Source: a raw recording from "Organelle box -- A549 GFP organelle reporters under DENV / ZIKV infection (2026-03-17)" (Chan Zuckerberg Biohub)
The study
Live human lung adenocarcinoma A549 cells, each well carrying one GFP-tagged marker, were imaged in 3D every 6 h on a spinning-disk confocal: two uninfected wells, one with Dengue virus and one with Zika virus.

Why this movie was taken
It is one of 9 fields of Dengue well C5, part of a collection comparing organelle markers across infected and uninfected wells; it was not chosen for any event. Left: GFP-tagged G3BP1, a marker for stress granules, as a maximum projection that may not span the cells' whole depth (gamma 0.7, fixed contrast, brightest parts can saturate). Right: label-free phase of the same field, one plane, reconstructed from brightfield. Scale 0.353 µm per pixel. Only 5 frames, at 0, 6, 12, 18 and 24 h after the first; filming began a few hours after virus was added, exact delay and dose not given. No channel reports which cells are infected. Cells can move, divide or detach unseen between frames. No correction for bleaching, drift or focus was added. Fields of one well may overlap and are not independent replicates.

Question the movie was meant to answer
Do the distribution and brightness of G3BP1, and the cells' number and shape, change over 24 h in a Dengue-exposed well, and does any change differ from uninfected wells?

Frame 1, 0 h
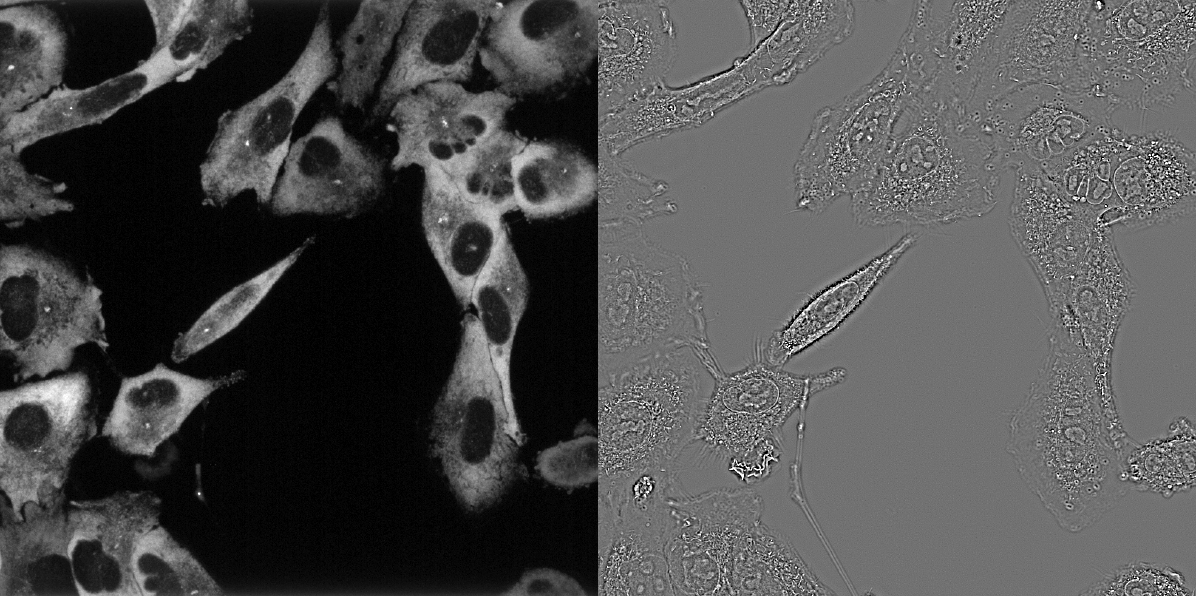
G3BP1 is an RNA-binding protein that stays dispersed in the cytoplasm while ribosomes are busy on mRNA. When stress stalls translation initiation, typically through eIF2α phosphorylation, exposed mRNA binds G3BP1 and the two condense into stress granules. Dengue replicates its RNA on remodelled ER membranes. In other work its double-stranded RNA can activate the kinase PKR, yet flaviviruses often restrain granule assembly, and dengue-2 noncoding RNA can bind G3BP1. The experiment therefore asks whether G3BP1 condenses, stays dispersed or changes in abundance, and whether the cells survive.

At this point, hours after virus addition, the cells look largely unstressed: G3BP1 fills the cytoplasm and is mostly excluded from nuclei. Many cells hold one or a few small puncta, often near the nucleus, as in the spindle-shaped cell and its angular neighbour. These are too sparse for a full stress response; they may be small granules or another G3BP1-containing body, possibly present without infection.

The A549 cells are well spread and subconfluent, with open substrate to migrate or divide into. The angular cell has thin extensions, probably protrusions or retraction fibres. Two adjoining cells contain clustered round G3BP1-poor compartments, perhaps fragmented nuclei from faulty mitosis, or vacuoles. Which cells are infected is unknown.

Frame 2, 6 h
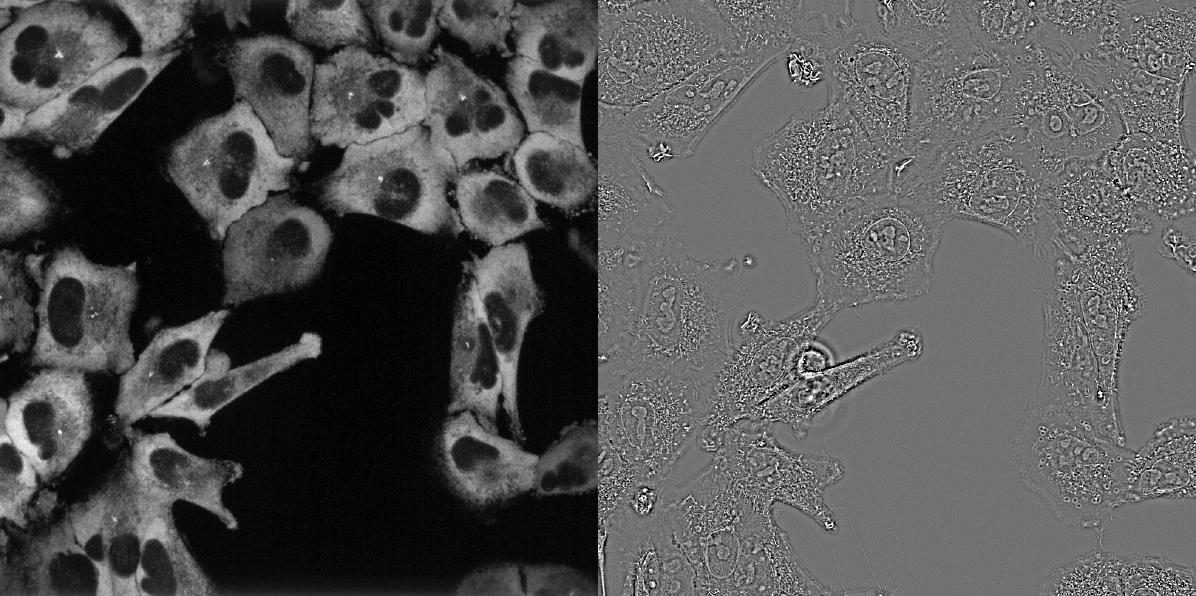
The cells keep G3BP1 soluble: it still fills the cytoplasm at roughly its earlier brightness, with no shower of granules, so nothing here points to widespread translational arrest. Many cells keep a bright spot or tight cluster of specks beside the nucleus, some more clearly clustered than before. One compact site per cell suggests a body near the centrosome or Golgi, probably held there by microtubules, more than classic stress granules, which usually scatter. Cells in the uninfected wells carry the same spot, so it belongs to this reporter line and is not a sign of Dengue.

The cells have meanwhile moved and regrouped. The upper ones now adjoin along closely matched borders, consistent with A549 cells crawling into contact, while an elongated cell at the gap ends in a blunt tip. Six hours is too long to trace every cell or count divisions.

Several cells hold multiple G3BP1-poor lobes, some with nucleolus-like structures in phase, favouring lobed or multiple nuclei over vacuoles. Small refractile bodies may be cell remnants, but most cells remain spread and attached.

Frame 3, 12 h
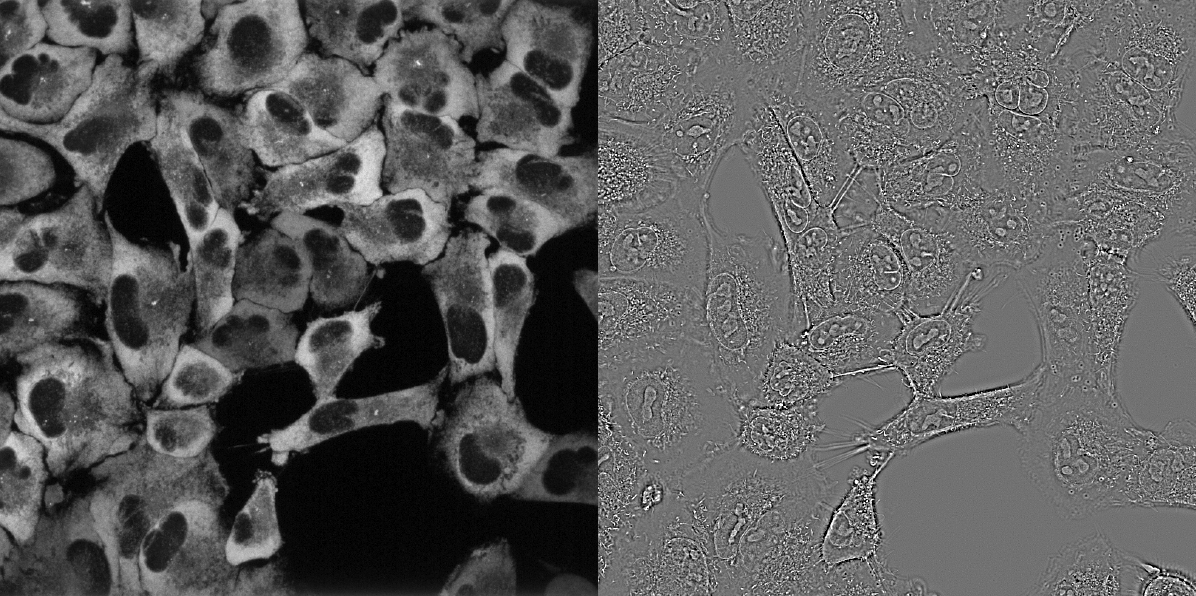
The cell population is expanding into open substrate, so Dengue exposure has not visibly stopped growth or attachment here by this time. Cells now cover about 64% of the field, up from 46% at 6 h, through spreading, division, immigration or a mix. Two small neighbours at the gap's lower left could be recent daughters. Three adjoining dim cells lie near where one dim cell sat at 6 h; one ordinary division in six hours could supply two of them, since reporter level is often inherited, but the third probably crawled in, and no division was caught. One elongated cell bridges the gap, and thin strands trail from several edges, probably retraction fibres left by crawling.

G3BP1 remains mainly soluble, with no field-wide granule assembly. The sparse spots persist near nuclei, so there is no sign so far of a stress-granule response. Several cells show a G3BP1-poorer zone beside the nucleus, clearest in the compact cells at the gap. Crowded ER and Golgi probably exclude the soluble protein there. Uninfected cells have a similar zone around their bright spot, so it needs no virus, although early remodelling of ER could deepen it unseen.

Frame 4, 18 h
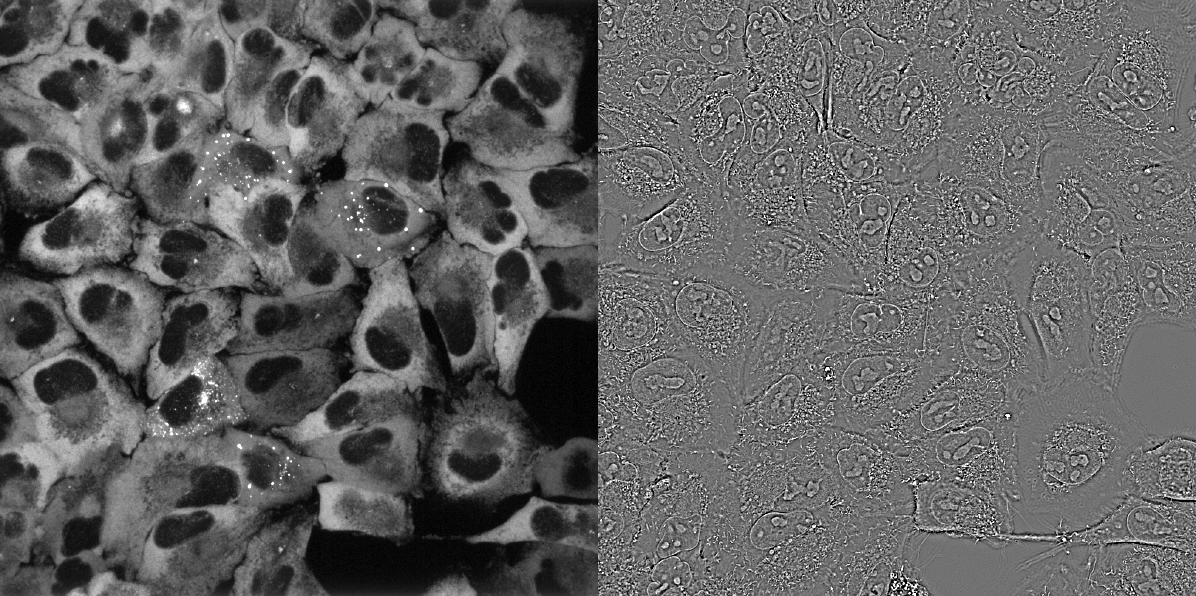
A minority of cells has now condensed G3BP1, in two forms. At least four are filled with bright scattered granules, while two neighbours near the upper left hold a single bright patch beside or between their nuclear lobes. Adjoining cells keep G3BP1 soluble, which points to a trigger acting inside individual cells rather than a shared insult such as heat or poor medium. Between the granules the cytoplasm keeps a mid-range G3BP1 level for this field, so much of the protein has not been drawn in.

One granular cell carries many fine specks, densest beside its nucleus; the others hold fewer, rounder bodies. These could be stages of coalescence, or different assemblies. Viral double-stranded RNA activating PKR could build stress granules. In A549 cells double-stranded RNA more often activates RNase L, giving small round G3BP1 bodies instead (PMC7008361), and dengue is reported to activate RNase L (PMC8177694). Granules alone do not mark infection, because a rare uninfected cell forms them too.

A few other cells hold a smooth, rounded zone of intermediate G3BP1 that sits in a bend of the nucleus. In other work flaviviruses gather ER into one such perinuclear replication compartment (PMC10754076), so this may be an early viral sign, though uninfected cells also have a looser juxtanuclear zone.

The granule-bearing cells remain spread and attached. Meanwhile the population has closed most of the central gap by spreading, migration and probably division.

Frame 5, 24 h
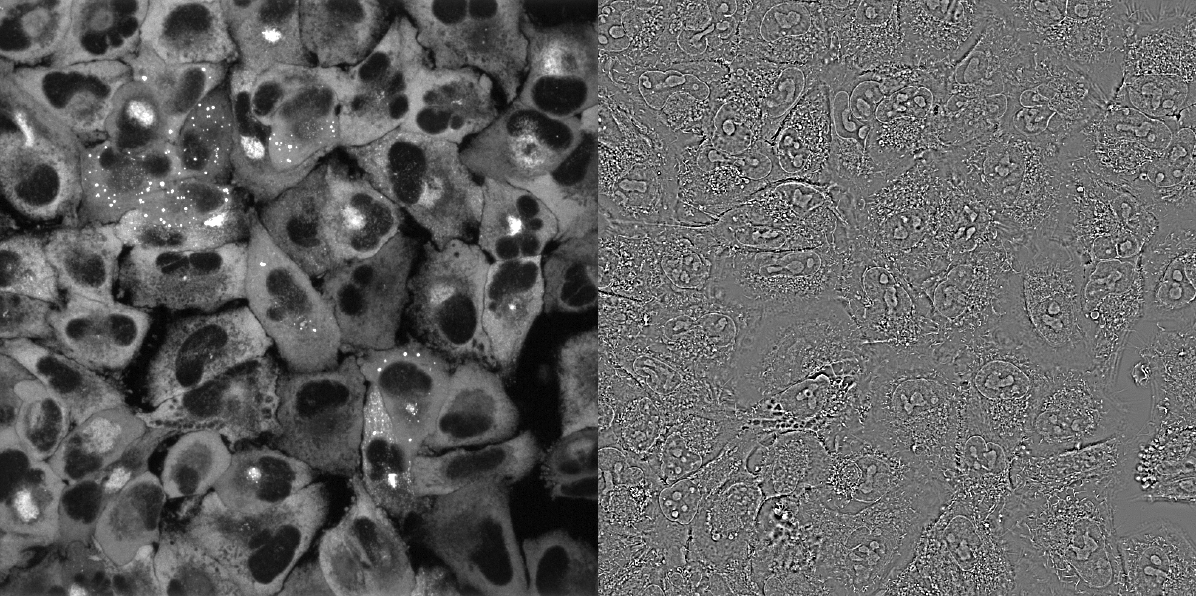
Many cells have now concentrated G3BP1 beside the nucleus. More than a dozen hold a bright patch, often seated in a nuclear indentation, where at 18 h only a couple near the upper left did. Some patches are hazy, others are clustered specks or compact bodies. They lie in the juxtanuclear region that was G3BP1-poor in many cells earlier, though I cannot show that the same cells switched.

The uninfected fields develop no such patches over the same 24 h, even where cells become as crowded, while another field of this Dengue well does, so the change goes with virus exposure rather than with age or density. Dengue, like Zika, replicates in ER gathered beside the nucleus (PMC10754076), and G3BP1 colocalizes with dengue RNA in infected liver-derived cells (PMC4081823), so viral RNA may be retaining G3BP1 there. Granules gathered along microtubules, or an aggresome-like deposit at the centrosome, would look similar. No marker shows that the patch-bearing cells are the infected ones.

Scattered granules are now in roughly half a dozen cells, some perhaps also with a patch, so the two may be linked, though I cannot trace individual cells. One cell has filled its edge with round G3BP1-free vacuoles, perhaps from membrane stress. Most cells remain spread and attached, without widespread death.

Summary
G3BP1 stays soluble while ribosomes occupy mRNA. When initiation stalls, exposed mRNA and G3BP1 can condense into stress granules. Dengue replicates its RNA on perinuclear ER and, in other work, can provoke or restrain this assembly.

From 0 to 12 h, the A549 cells kept G3BP1 mainly soluble, with only a spot or a few specks near each nucleus and, in several cells, a G3BP1-poorer zone there. Uninfected cells show both features. At 18 h at least four cells had condensed G3BP1 into scattered granules and two held a bright juxtanuclear patch, beside neighbours that kept it soluble, so the trigger probably acts cell by cell. By 24 h more than a dozen cells held a patch, while scattered granules were in roughly half a dozen.

Meanwhile the cells migrated, probably divided, and closed most of the gap by 18 h, without widespread death. Viral RNA held in replication compartments, clustered granules or a centrosomal deposit could explain the patches; infection was never directly visible.

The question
Yes for distribution. In this Dengue field G3BP1 is mainly soluble at 0, 6 and 12 h, condensed in a minority at 18 h, and patchy beside many nuclei at 24 h. A second field of the same well also gains granules and patches. Three uninfected fields from two wells gain no patches, although two of them become equally crowded (about 76% of the field covered, against 78% here); each of two had one granular cell at some time. The patches therefore separate Dengue from uninfected here, while granules alone are only more frequent. With one Dengue well compared, a difference between wells cannot be excluded.

Diffuse brightness does not change: the typical level across cells stays within a few percent for 24 h. Local brightness rises in granules and patches, where saturation prevents measuring total abundance.

Cell number rises from about 25 to about 60, counting cut cells at the edges, and covered area from 36% to 78%; spread or spindle-shaped cells become packed and polygonal. Division and immigration cannot be separated. Uninfected fields also fill and pack, so this shows no clear Dengue effect.

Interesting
1. G3BP1 patches occupy nuclear indentations at 24 h, and at 18 h a few cells had a smooth rounded zone in the same place. Flaviviruses concentrate ER into a perinuclear replication compartment (PMC10754076), and G3BP1 colocalizes with double-stranded RNA in Zika infection (PMC6613768), so the patches could be replication sites retaining G3BP1, or centrosomal deposits. The patches and their absence from uninfected fields are clear; their identity is not. Stain for double-stranded RNA, NS3, an ER marker and pericentrin.

2. Cells build two kinds of assembly, scattered granules and patches, and a few may hold both. Both are present by 18 h, so the movie does not show which comes first. They might reflect PKR versus RNase L activity, or stress versus viral RNA binding. The difference is clear, the cause a guess. Image every 10 minutes, stain for eIF2α phosphorylation and poly(A) RNA, and knock out PKR or RNase L.

3. Many cells have lobed or multiple nuclei from 0 h, and so do cells in the uninfected wells, so Dengue did not cause them. They probably reflect faulty mitosis in this line; I am fairly sure of the lobing, not its cause. Label DNA and lamin, follow divisions, and compare the parental line.

